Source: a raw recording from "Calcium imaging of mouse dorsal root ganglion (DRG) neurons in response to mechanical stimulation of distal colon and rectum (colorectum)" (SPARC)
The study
The authors image whole ganglia kept connected to the colorectum ex vivo, to characterise how colorectal afferents respond to mechanical and chemical stimuli and where their cell bodies lie in thoracolumbar and lumbosacral DRGs.

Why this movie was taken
It is one of many recordings made across ganglia, mice and stimuli, not chosen for what it shows, and it may be uneventful. It shows the T12 DRG of a female mouse, 25.1 weeks, saline group. VGLUT2 sensory neurons express GCaMP6f (brighter when calcium rises); widefield. The stimulus, read from the file name, is probably graded colorectal distension (15 to 60 mmHg); onset times are not recorded. Only a small share of a ganglion's neurons serve the colon. Top: fluorescence as deposited, reduced in size. Bottom: same field, aligned, each spot's rise over its baseline relative to its surroundings (black none, white 4%), lightly smoothed; it hides field-wide changes, and focus shifts, movement or debris can light it up. Rings or crescents there during shifts are probably dust. 175 frames, one in 12 of 2100, so brief events can be missed. No time stamps (complete recordings in this series last about 30 to 35 s); scale not recorded.

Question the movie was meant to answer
Do any neurons in this ganglion change their calcium signal during the recording, and if so, which, when and for how long?

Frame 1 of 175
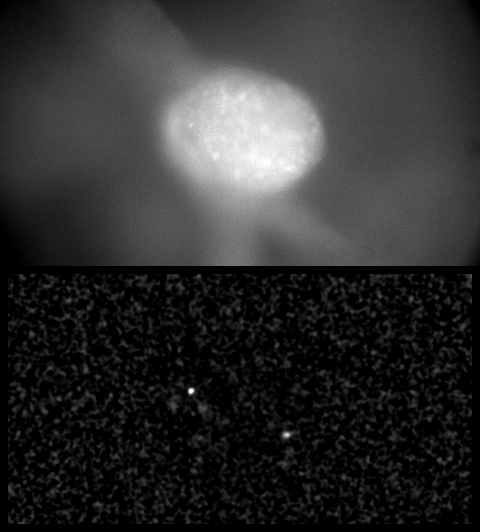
The T12 ganglion holds the cell bodies of sensory neurons whose axons run out through the spinal nerve and in through the dorsal root; the dim, out-of-focus cords leaving the oval ganglion are probably these. VGLUT2 neurons, which include many nociceptors and visceral afferents, carry GCaMP6f. When the colon wall stretches, mechanically gated channels in an afferent's endings should depolarise it. Spikes that invade the soma open voltage-gated calcium channels, and the sensor brightens, then fades over roughly a second or more as calcium is pumped out. Distension, if that is the stimulus, tests which few of these cells serve the colon and respond to stretch.

Most neurons look quiet, resting as a dense mosaic of steadily fluorescent somata with no rise above baseline. Two compact spots are already raised: a small, sharp one near one flank of the ganglion and a weaker one near the opposite margin, both coinciding with bright points in the raw image. They may be neurons with raised calcium as recording begins, from ongoing firing or an earlier stimulus. The sharper spot is small for a soma, so debris or a focus difference remains possible. A decay, or repeated transients, in later frames would favour calcium; one frame cannot settle it.

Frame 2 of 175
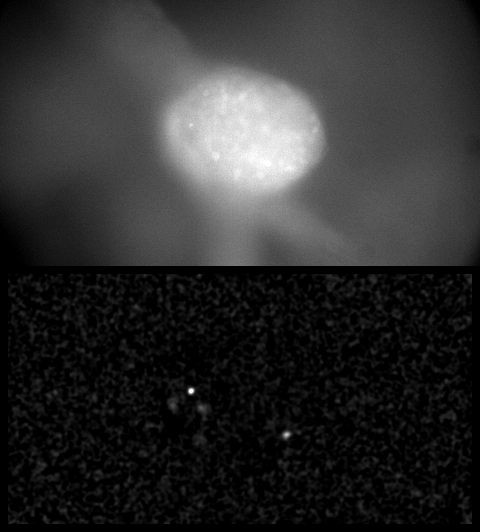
No new activity can be claimed over this interval, which is only about 0.2 s if the recording runs the usual 30 to 35 s. Both raised spots hold in place without measurable decay. That is too short a time to rule out calcium, because a soma usually needs a second or more to clear it and GCaMP6f adds its own lag.

Two broader, fainter patches beside the sharp spot now stand out better, with a third, weaker one farther along the same flank. All three were already hinted at in the first frame, and the surrounding noise has dropped, so they probably became easier to see rather than switched on. They are larger and softer-edged than the sharp spot, as slightly out-of-focus somata would be, and could be neurons with modestly raised calcium. A small early focus difference could also raise neighbouring patches together. If they fade at different times, separate neurons become more likely; if they fade in step, focus does.

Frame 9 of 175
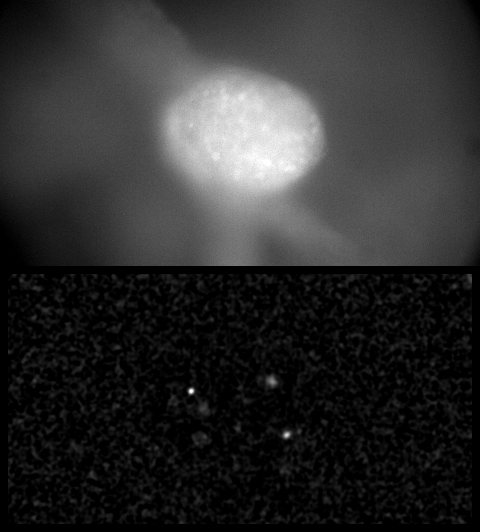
A neuron in the interior of the ganglion, on the same side as the weaker margin spot, has probably begun to fire. Its soma-sized patch is absent at frame 2, faint by frame 4, clear by frame 7 and roughly level through frame 9. At about 0.2 s per frame that is a rise over roughly half a second to a second, slower than GCaMP6f usually takes for one spike, so a short train adding calcium step by step is more likely. Onset alone cannot say whether colonic stretch or spontaneous firing drove it.

Of the patches beside the sharp spot, the one nearer the ganglion edge has sunk close to the noise while its neighbour persists. Fading out of step favours separate neurons over a shared focus shift. A faint patch next to the margin spot also rose and faded, and a compact spot deeper in the ganglion flashed at 8 to 9; both are too weak to count firmly.

The margin spot shows no clear decay after more than a second, which suits sustained calcium or a static feature better than one brief transient. The sharp spot begins to ease by frame 9, although the display ceiling hides the start of any fall.

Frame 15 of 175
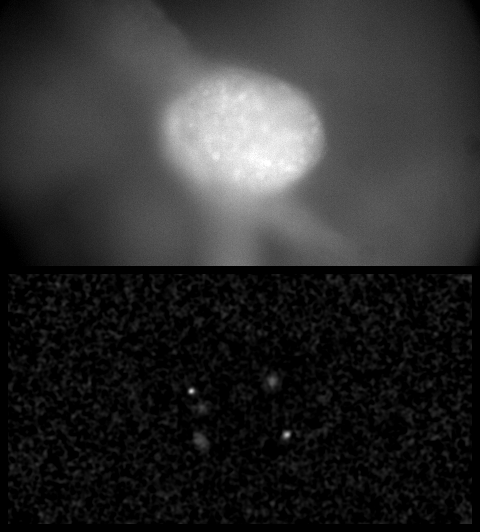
A neuron near the ganglion edge, the weak patch farther along the flank from the sharp spot, is now gaining calcium. Its faint signal, already present at frame 9, is clearly stronger from about frame 13 and highest at frame 15, a climb of about a second. So gradual a rise suggests repeated spikes adding calcium faster than it is cleared, not one spike. The patch also elongates as it brightens, so a second, overlapping soma may be joining in; blur makes this uncertain.

The interior neuron is now fading while staying in place, as expected if its firing has slowed and calcium is being pumped out or buffered. This rise and partial fall strengthens the case for a real transient. Opposite trends in these cells argue against one uniform focus change, though not against local tilt.

The sharp spot has also dimmed modestly, which weakens the static-debris reading without excluding it. The margin spot and the patch beside the sharp spot persist. Nothing here links this staggered activity to colonic stretch.

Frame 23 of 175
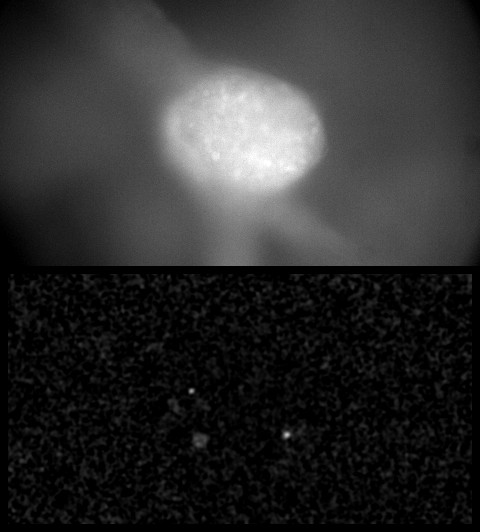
The interior neuron has finished its transient: its signal keeps falling from frame 15, is about halved by 18 and is lost in the noise by about 21. It was therefore detectably raised for roughly 3 s, with the final fall taking about a second. That fits firing that stopped, leaving pumps and buffers to clear calcium from the soma; any residual elevation below the noise would be missed.

The edge neuron farther along the flank stays raised in a more compact, rounder patch, so its earlier elongation may have been a brief contribution from a neighbour, or blur. Beside the sharp spot, the inner patch fades almost away while the one nearer the edge returns faintly by frames 22 to 23. That could be a second bout of firing in that cell, though it is weak.

The sharp spot keeps dimming over seconds, whereas the margin spot barely changes, so a static bright feature remains plausible for the latter. These separate time courses favour individual cells over shared focus drift, but do not identify a stimulus.

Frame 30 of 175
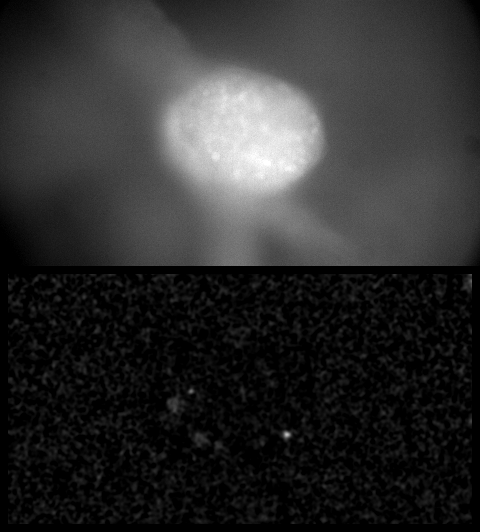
The neuron beside the sharp spot, on its ganglion-edge side, is gaining calcium again. Its faint signal changes little through frame 25, then strengthens from about frame 28 into a rounder, soma-sized patch by frames 29 to 30. This supports the second bout suggested earlier and is easiest to explain as renewed spiking adding calcium faster than the cell clears it. A dim extension below it around frames 27 to 29 could be a neighbouring soma, but is too weak to count.

The edge neuron farther along the flank fades gradually over the same second or so, probably because its firing has slowed and pumps are gaining on the remaining calcium. Its inward side shows a faint new spot only at frame 30, so that needs confirmation.

The sharp spot dims further while the margin spot holds. One soma rising as its neighbour falls again favours independent firing over a shared focus change, though out-of-phase activity reveals nothing about when, or whether, the colon was stretched.

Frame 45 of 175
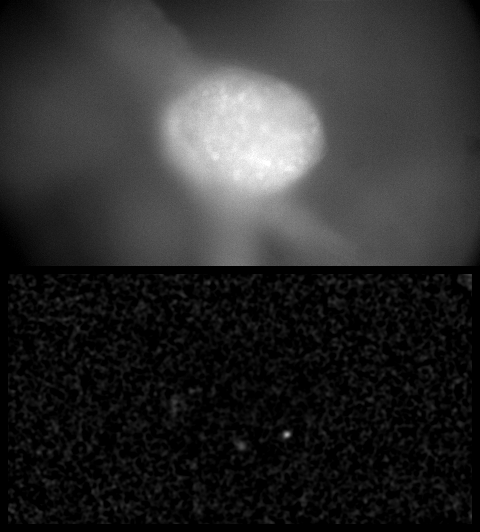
A new neuron on the inward side of the edge neuron has fired a brief bout. The faint spot at frame 30 is confirmed as it strengthens in place to a peak at frame 33, then fades through 37 and is lost by about 40. That is under a second of rise and about a second of fall, as expected from a short spike train followed by calcium clearance. The edge neuron itself finishes fading over the same period.

By frames 40 to 43 a different soma, between that cell and the margin spot, has become active, and it is still raised at 45. Deeper in the ganglion, a small compact soma flashes once: its signal appears within one or two frames at 34 to 35, reaches about 2.5% in the raw image, and decays over roughly half a second. A rise this fast with a slower fall is what one spike or a very short burst gives in GCaMP6f, and it lies where a weaker flash occurred at 8 to 9.

Beside the sharp spot, the neuron holds through about 43, then weakens, while the sharp spot nearly disappears. The raw somata stay equally sharp, so general defocus does not explain that loss. The margin spot has eased only slightly, still compatible with a nearly static feature.

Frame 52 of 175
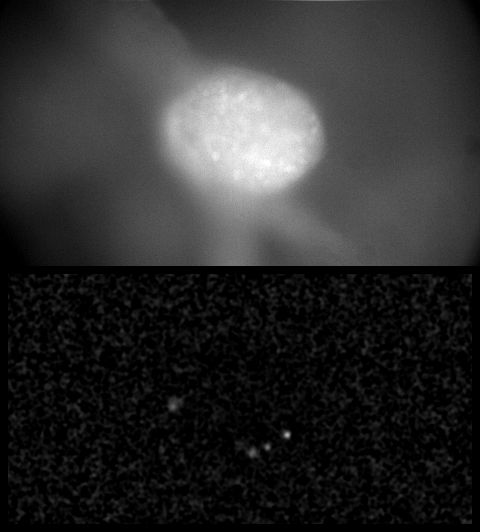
Two more neurons become active in turn between the soma that was raised at frame 45 and the margin spot. The first is faint at frame 46, clear by 47, strongest around 49 to 51 and slightly weaker by 52. The second, smaller one emerges at about 49 to 50 and is distinct by 51. Meanwhile the earlier soma fades in place, still faintly visible, so its calcium is probably being cleared after firing slowed. The compact soma deeper in the ganglion flashes again at 46 to 49, in the same place and with the same fast rise and fall as at frame 35, so it probably fires single spikes or short bursts repeatedly. Because these signals overlap in time at separate fixed positions, one drifting particle cannot explain them.

The stepwise order along the margin could be chance, shared input or local coupling. In other work, satellite glia can affect neuronal excitability, but in uninjured ganglia their calcium was not time-locked to neuronal firing (PMC11024818), so coupling is only a guess here. A slight local tilt in focus could also brighten adjacent somata in turn.

The neuron beside the sharp spot strengthens steadily and becomes more compact, having weakened at 45, probably because firing picked up again. The margin spot persists, with no clear transient.

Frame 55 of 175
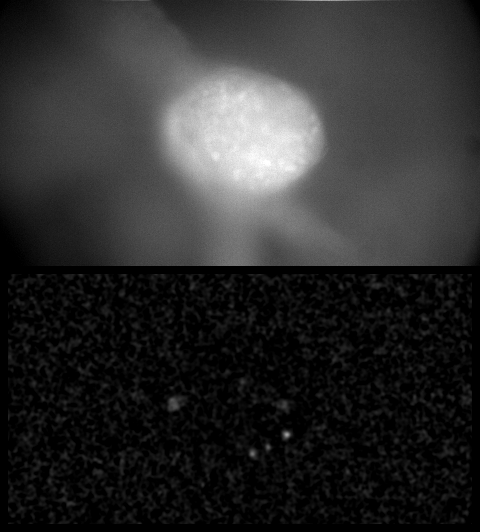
Another neuron, deeper in the ganglion than the margin spot, is probably starting to fire. Its soma-sized patch is absent at frame 53, barely hinted at in 54 and distinct at 55, so calcium has become detectable within about 0.4 s. It lies nearly three soma widths from the interior neuron that fired at the start, so this is a different cell and not a second bout. A weaker spot farther inside appears at about the same time and needs confirmation. The ganglion has shifted very slightly since 52 but its somata stay as sharp as before, so a general focus change is an unlikely cause; a local one is not excluded.

Of the cells near the margin spot, the one that fired first has nearly faded into the noise, about 3 s after it appeared, as expected once calcium is cleared. The next neuron stays raised, while the small one weakens slightly. The neuron beside the sharp spot broadens inward at 55, possibly a neighbouring soma or blur. The margin spot still shows no clear transient.

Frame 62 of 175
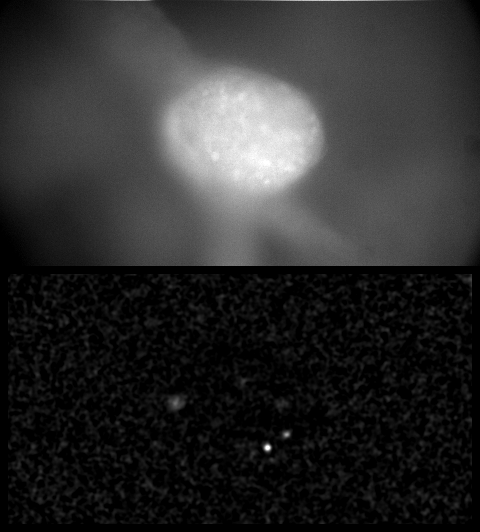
The small neuron near the margin spot is probably firing a second, stronger bout. Its signal falls to about half by frame 57, returns by 59 and climbs past 4% above baseline by about 61, while a bright point appears at the same place in the raw image. A rise over roughly 0.8 s suggests a spike train adding calcium faster than the cell clears it. The spot is very compact for a soma, so a particle or local focus change is not excluded, although the ganglion as a whole stays sharp; a decay in place would favour calcium.

Its neighbour, still raised at 55, fades to a faint patch by 60 to 62. The deeper neuron peaks around 57 to 58 and then fades, confirming a brief transient. The compact soma that flashed at 35 and 47 flashes weakly again at 59 to 61, now the third similar event about 2.5 s after the last, which suits slow, repeated spiking. The margin spot has now dimmed modestly, weakening the static-feature reading. The neuron beside the sharp spot stays raised, and its inward extension has merged into a rounder patch. None of this timing identifies colonic stretch as the cause.

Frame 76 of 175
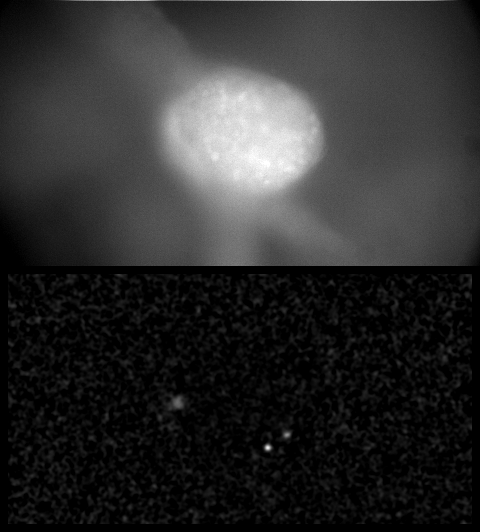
The small neuron near the margin spot probably keeps firing through most of this interval. Its signal stays near the 4% display ceiling, with only a shallow dip around 67, until about frame 74, and only then begins to fall in place, remaining clearly raised at 76. A plateau of more than 2 s outlasts a single-spike GCaMP6f transient; in other DRG work this sensor separated individual spikes up to 4 Hz (PMC6513768). Continued spiking, or a large calcium load, would explain it. The margin spot dims only modestly, and the raw somata keep their sharpness, so general defocus is not the cause.

Beside the sharp spot, the neuron's signal drops to about a third by 66, then climbs back almost fully by 72 to 75, suggesting a pause and renewed spiking. The recovered patch lies slightly inward, so a neighbouring soma may be contributing. The deeper neuron finishes fading into the noise by about 67, and no new cell is convincingly recruited.

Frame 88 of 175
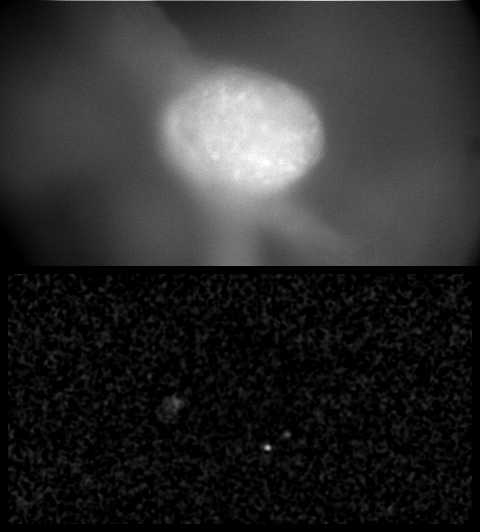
A second source of signal has probably appeared beside the neuron near the vanished sharp spot, but it can no longer be called a single firing soma. The compact patch at frame 76 extends toward the ganglion edge by 78, is elongated around 80 to 82, and by 88 is dimmer, broader and faintly ring-like. Adjacent neurons firing at different depths, with the first clearing calcium, could produce this; a defocused particle or local focus change is now equally plausible, since the patch spans several of the somata visible in the raw mosaic.

The small neuron near the margin spot stays raised, dipping around 80 and recovering by 86 before easing again. That fits intermittent spiking topping up calcium, though one dip is weak evidence. The margin spot dims slowly throughout, so the two do not simply move together.

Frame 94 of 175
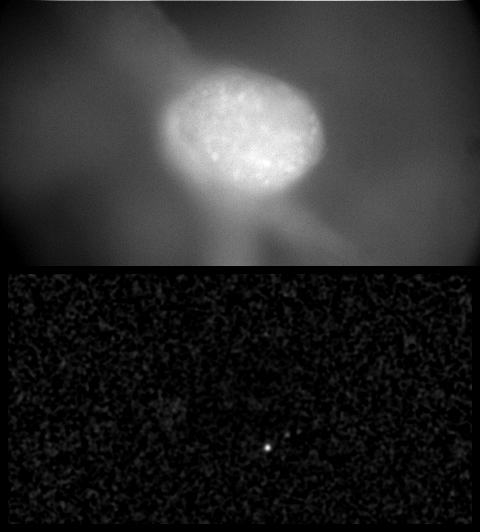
The small neuron near the margin spot has probably resumed stronger firing. Its signal, easing at 88, recovers by about 89 to 90 and is larger and near the display ceiling by 94, still fixed on the bright soma-sized point in the raw image. Renewed spike bursts would add calcium faster than the cell clears it, and this second dip and recovery makes intermittent firing more likely than one slow decay. The margin spot meanwhile sinks almost into the noise, so a shared focus change is a poor explanation, though a local one remains possible.

Beside the vanished sharp spot, the broad patch loses its ring-like form, becomes elongated and patchy around 91 to 92, and is barely detectable by 94. A soma clearing calcium should dim while keeping its outline, so the changing shape favours a defocused particle or focus effect over neurons here. That also weakens earlier readings of repeated bouts in this cell. A faint point beyond the margin spot at 94 needs confirmation.

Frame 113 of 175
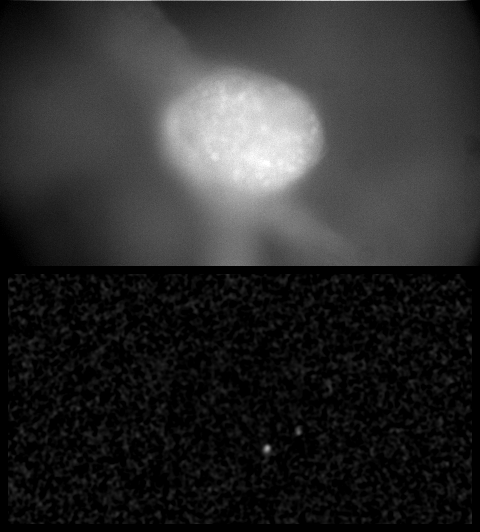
A neuron just beyond the margin spot has probably fired a bout. The faint point at frame 94 is confirmed: it is distinct by 97, strongest around 98 to 103, then dims by about 107 to 110 and stays raised at roughly two thirds of its peak at 113. A rise over about a second fits repeated spikes adding calcium step by step, followed by partial clearance once firing slowed. Its outline broadens near the peak, so an adjacent soma or blur may contribute. The margin spot stays weak through about 102, then sinks into the noise.

The small neuron dips at about 96, recovers by 100 to 107 and is dimmer by 113, again suggesting intermittent firing. Its patch is now slightly shifted and elongated while the other somata stay sharp, so a neighbouring cell or slight local movement may explain part of this last decline.

The compact soma deeper in the ganglion, which flashed three times between frames 35 and 60, gives another brief transient at 98 to 100 after about 7 s of silence. On the opposite flank, the broad patch is gone by about 112, leaving no clear activity there. This recruitment cannot be tied to colonic stretch.

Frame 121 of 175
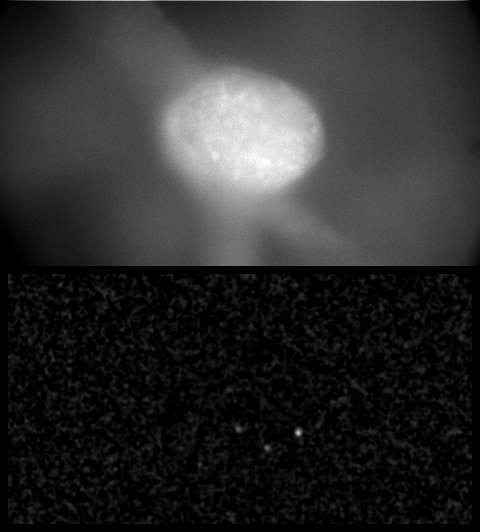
The small neuron and the neuron beyond the vanished margin spot have swapped activity. The small one, stronger at frame 113, dims in place from 115, mostly by 118, then levels off at a low but visible signal. Over less than a second its firing has probably slowed, letting pumps and buffers remove much of the calcium, while occasional spikes or slow clearance keep some of it raised. Its neighbour, only partly raised at 113, climbs steadily and has nearly doubled by 121, so this cell has probably resumed spiking faster than it can clear calcium.

Both signals stay at fixed positions while moving in opposite directions, so one drifting particle or a uniform focus change explains them poorly. The ganglion does shift slightly at 119 to 121, but most of the exchange comes before that.

The compact soma deeper in the ganglion flashes twice, briefly at 114 to 115 and more strongly at 120 to 121. It lies where the earlier brief flashes occurred and again rises within about 0.2 s, which supports a neuron firing isolated spikes or short bursts. The last flash coincides with the small shift, but the others do not. None of these bouts reveals the timing of colonic stretch.

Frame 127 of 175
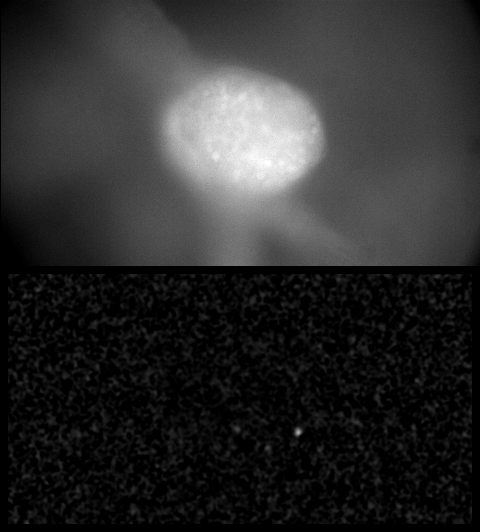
The neuron beyond the vanished margin spot, now the main active cell near the margin, is probably still firing. Its signal stays high and fixed in place for the full interval, about 1.2 s, with little net change. GCaMP6f would normally show a clear fall over that time once spiking stopped, so continued spikes are probably replacing the calcium that the pumps remove, although a large, slowly cleared load could look similar.

The small neuron remains detectable through about 126 but is nearly in the noise by 127. Its low signal was therefore probably the slow tail of clearance rather than renewed spiking.

The compact soma deeper in the ganglion decays from its flash at 121 over about half a second, then flashes again at 126 to 127, within about a soma radius of the first position. Two separate brief transients about a second apart suit a neuron firing single spikes or short bursts at a higher rate than before. No other cell is convincingly recruited, and neither the sustained response nor the flashes date a colonic distension.

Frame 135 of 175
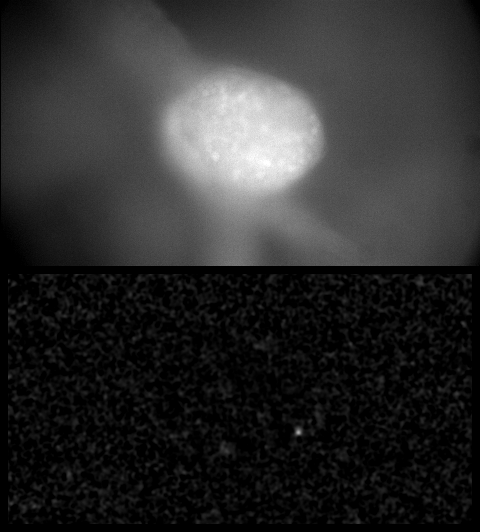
The neuron near the ganglion margin is still the only one with a sustained rise in calcium. Its signal holds in place through about 131, dips by 133 to 134 and has partly recovered by 135. That suggests firing briefly slowed and then resumed; the raw somata stay equally sharp, so general defocus is not needed to explain it.

The compact soma deeper in the ganglion flashes again, rising within one or two frames to a peak at 130 and decaying into the noise by about 135. This is its third transient in about 2 s. The small neuron shows only a slight rise at 130 to 131 and is then lost, so most of its calcium has been cleared. A small movement could account for that slight rise, but not for the much larger, fast-rising flash in the other cell.

A broad, faint patch near the opposite part of the ganglion edge emerges at 129 to 130 and persists to 135. It could be an out-of-focus neuron beginning to fire, but even fainter diffuse patches appear elsewhere by about 132, so a local focus change is as likely. That patch cannot be counted as a neuron yet.

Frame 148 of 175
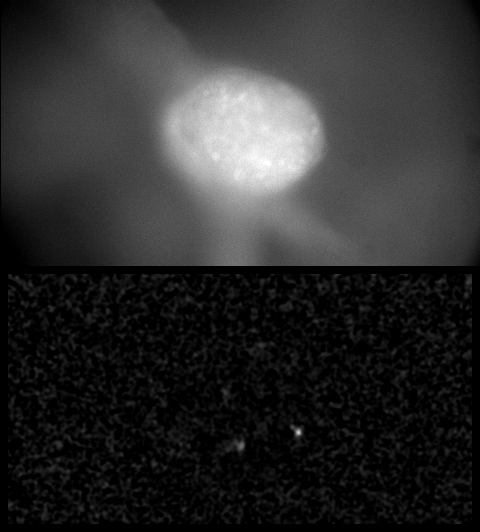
A neuron near the opposite part of the ganglion edge is probably firing again. Its signal is in the noise at frame 143, faint by 145 to 146 and clear by 148, a rise over about a second or less, as a short spike train would produce as it opens somatic calcium channels. It lies in the same place as the soma that was active around frames 40 to 52, so this is most simply a second bout in that cell about 20 s later; a recurring local focus effect remains possible.

This is not the broad patch noted at 135. That one strengthened slightly to 139, weakened by 141 and was almost gone by 144, and the renewed signal appears beside it, toward the margin neuron. The gap between them favours two sources, and a particle drifting from one to the other would be unlikely to stop exactly on the earlier active soma.

The margin neuron never finished clearing its calcium: it dips at about 142 and is back to its former level by 144 to 147, probably because spiking picked up. A small extension on its inward side could be an adjacent soma or slight movement. Both cells brightening together could reflect shared input, chance or focus; it does not identify colonic stretch.

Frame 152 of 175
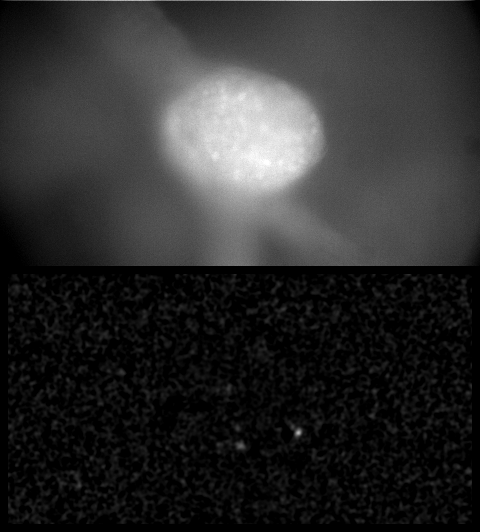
The two neurons already active near the ganglion margin keep their calcium raised, but the one that came on again at about 146 has probably stopped gaining it. Its signal, still broad toward one side at 148, becomes more compact by 150, then stays roughly level through 152. A soma that fired a short train and is now clearing calcium slowly would do this, as would lower-rate firing. Persistence in place for about a second strengthens the case for a real cell, although loss of the diffuse side could equally be a small focus change.

The margin neuron stays bright with little decay, so spikes are probably still replacing what its pumps remove. Its inward extension lengthens at 150 and weakens by 152, too briefly to identify a neighbouring soma.

The faint spot just inward of these cells at 151 to 152 is at the same place as the compact soma that flashed earlier, so it is probably another brief transient in that neuron, about 4 s after its last. A further faint spot beside the renewed cell, on the side away from the margin neuron, is barely visible at 152 and needs confirmation. Other flecks deeper in the ganglion do not persist and do not count as recruitment.

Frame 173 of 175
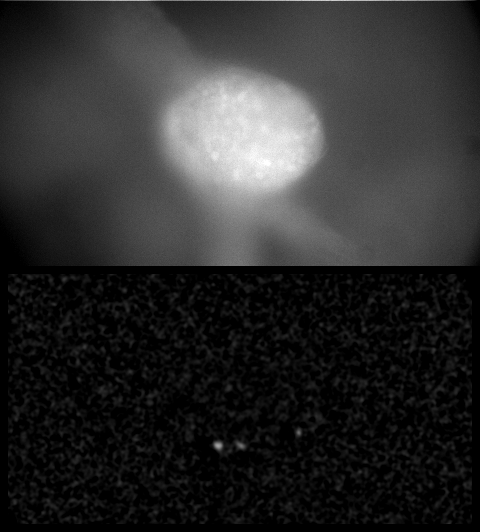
A third neuron near the ganglion edge, beside the renewed one on the side away from the margin neuron, has probably fired two bouts. Its compact signal peaks around 155 to 158, is mostly lost by 163, is near the noise at 168 to 169, then climbs from 170 to a stronger level at 173. It sits exactly where a soma fired at frames 30 to 37, so the same neuron has probably been active three times, and two neighbouring somata are more likely than a drifting particle. The broad patch that faded by 144 was centred slightly to one side.

The renewed neuron stays raised throughout, probably through continued low-rate firing. The compact soma inward of them flashes twice, at about 155 to 157 and 162 to 164, each time decaying in about a second; matching its earlier flashes in place and shape, it counts as a repeatedly active neuron.

The margin neuron holds to about 164, then dims to roughly half by 173, as if firing has slowed and pumps are removing calcium after about 16 s of elevation since frame 94. A local focus tilt could contribute to these opposite trends. Another faint patch deeper in the ganglion is too diffuse to count, and nothing here dates a colonic distension.

